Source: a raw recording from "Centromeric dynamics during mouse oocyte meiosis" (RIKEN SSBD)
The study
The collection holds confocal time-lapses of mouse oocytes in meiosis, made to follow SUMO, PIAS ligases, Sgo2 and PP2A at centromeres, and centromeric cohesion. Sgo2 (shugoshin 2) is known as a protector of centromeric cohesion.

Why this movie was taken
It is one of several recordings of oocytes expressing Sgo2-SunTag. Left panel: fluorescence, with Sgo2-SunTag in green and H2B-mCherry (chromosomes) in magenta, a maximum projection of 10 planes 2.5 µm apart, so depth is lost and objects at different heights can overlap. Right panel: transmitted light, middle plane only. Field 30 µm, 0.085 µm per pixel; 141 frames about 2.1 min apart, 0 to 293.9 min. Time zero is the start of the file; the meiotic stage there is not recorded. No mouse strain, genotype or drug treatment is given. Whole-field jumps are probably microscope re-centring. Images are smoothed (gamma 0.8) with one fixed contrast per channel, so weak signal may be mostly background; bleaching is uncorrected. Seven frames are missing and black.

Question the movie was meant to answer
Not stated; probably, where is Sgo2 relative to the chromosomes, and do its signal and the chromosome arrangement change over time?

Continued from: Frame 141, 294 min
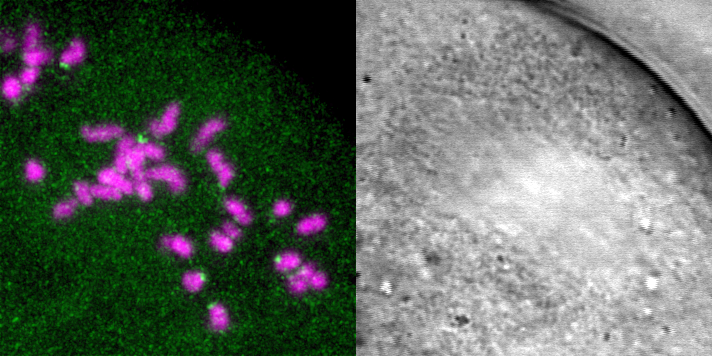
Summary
The oocyte divides homologues in meiosis I while keeping sister centromeres joined for meiosis II. Sgo2 is known to support this by recruiting PP2A to protect Rec8 from separase. At 0 min, probably late metaphase I, condensed chromosomes carry about a dozen Sgo2-SunTag foci. Anaphase I separates two chromosome sets from 2 to about 10 min, and a furrow forms by 8–10 min. The retained set packs into a compact mass by 34 min, with no visible nucleus, while the polar body probably forms beside it. From 71 to 88 min the clump loosens into prometaphase II, on a normal schedule (PMC6680117), and Sgo2 foci return to chromosome ends. The chromosomes scatter by 120 min, gather around a hollow at 151 and 168 min, then spread along an elongating granule-poor zone by 206 min. A rough central band at 239 min fails to become a plate, and the chromosomes span about 33 µm by 294 min. Normal oocytes congress in about 70 ± 20 min (PMC6680117), so alignment here has failed or is badly delayed. Single chromatids, microtubule pushing on arms and unstable attachments probably drive this scatter. No anaphase II is seen.

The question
The movie answers the presumed question partly. Sgo2-SunTag lies at chromosome ends, as expected for telocentric centromeres. This is clearest on separated chromosomes at 120 and 206 min, though no centromere marker confirms it. Its signal changes: about a dozen foci at 0 min, a handful at 2–4 min, none convincing from 6 to 76 min, faint specks at 78 min, many by 88–120 min, brightest around 130 min, then a slow fade to about half by 294 min. H2B does not fade in parallel, but bleaching of the Sgo2 reporter is uncorrected. Chromosome arrangement clearly changes, from anaphase I to a packed mass to scattered prometaphase II. Projection and depth prevent reliable measurement of Sgo2 per centromere. The movie cannot show PP2A activity, prove intact cohesion, or say why alignment fails.

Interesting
1. Sgo2 foci disappear within about 5 min of anaphase I and return at 78–88 min as chromosomes loosen. Two other oocytes of the series, filmed through anaphase I, show the same loss and return. Mouse spermatocytes likewise lose Sgo2 around telophase I and reload it in interkinesis (PMC2652116). In mouse oocytes both Mps1 and Bub1 place Sgo2 (PMC5612927), so either could drive reloading. I am confident that foci return, but less sure that Sgo2 was truly absent before. Staining endogenous Sgo2 in timed oocytes, with Mps1 or Bub1 inhibited, would test this.

2. About 30 bodies, mostly short rods, are distinguishable from about 120 min, against 20 expected sister pairs, and their number hardly rises afterwards. Isolated rods hold roughly half the H2B expected for a pair from the time they first separate. Sisters therefore probably parted early, at or soon after anaphase I, despite Sgo2's return. Confidence is moderate, because splayed arms and projection distort both estimates. Chromosome spreads with kinetochore and Rec8 staining, compared with oocytes lacking the reporter, would test this.

3. Chromosomes gather and scatter repeatedly, often with arms outward and Sgo2 inward. Three other oocytes of the series also scatter without a lasting plate, so this is not one odd cell, but no control without the reporter is available. Arm-pushing forces may exceed centromere pulling, or single chromatids may lack balanced attachment. The movement is clear, but the cause is uncertain. Imaging microtubules and kinetochores in three dimensions while reducing chromokinesin activity would help separate these explanations.

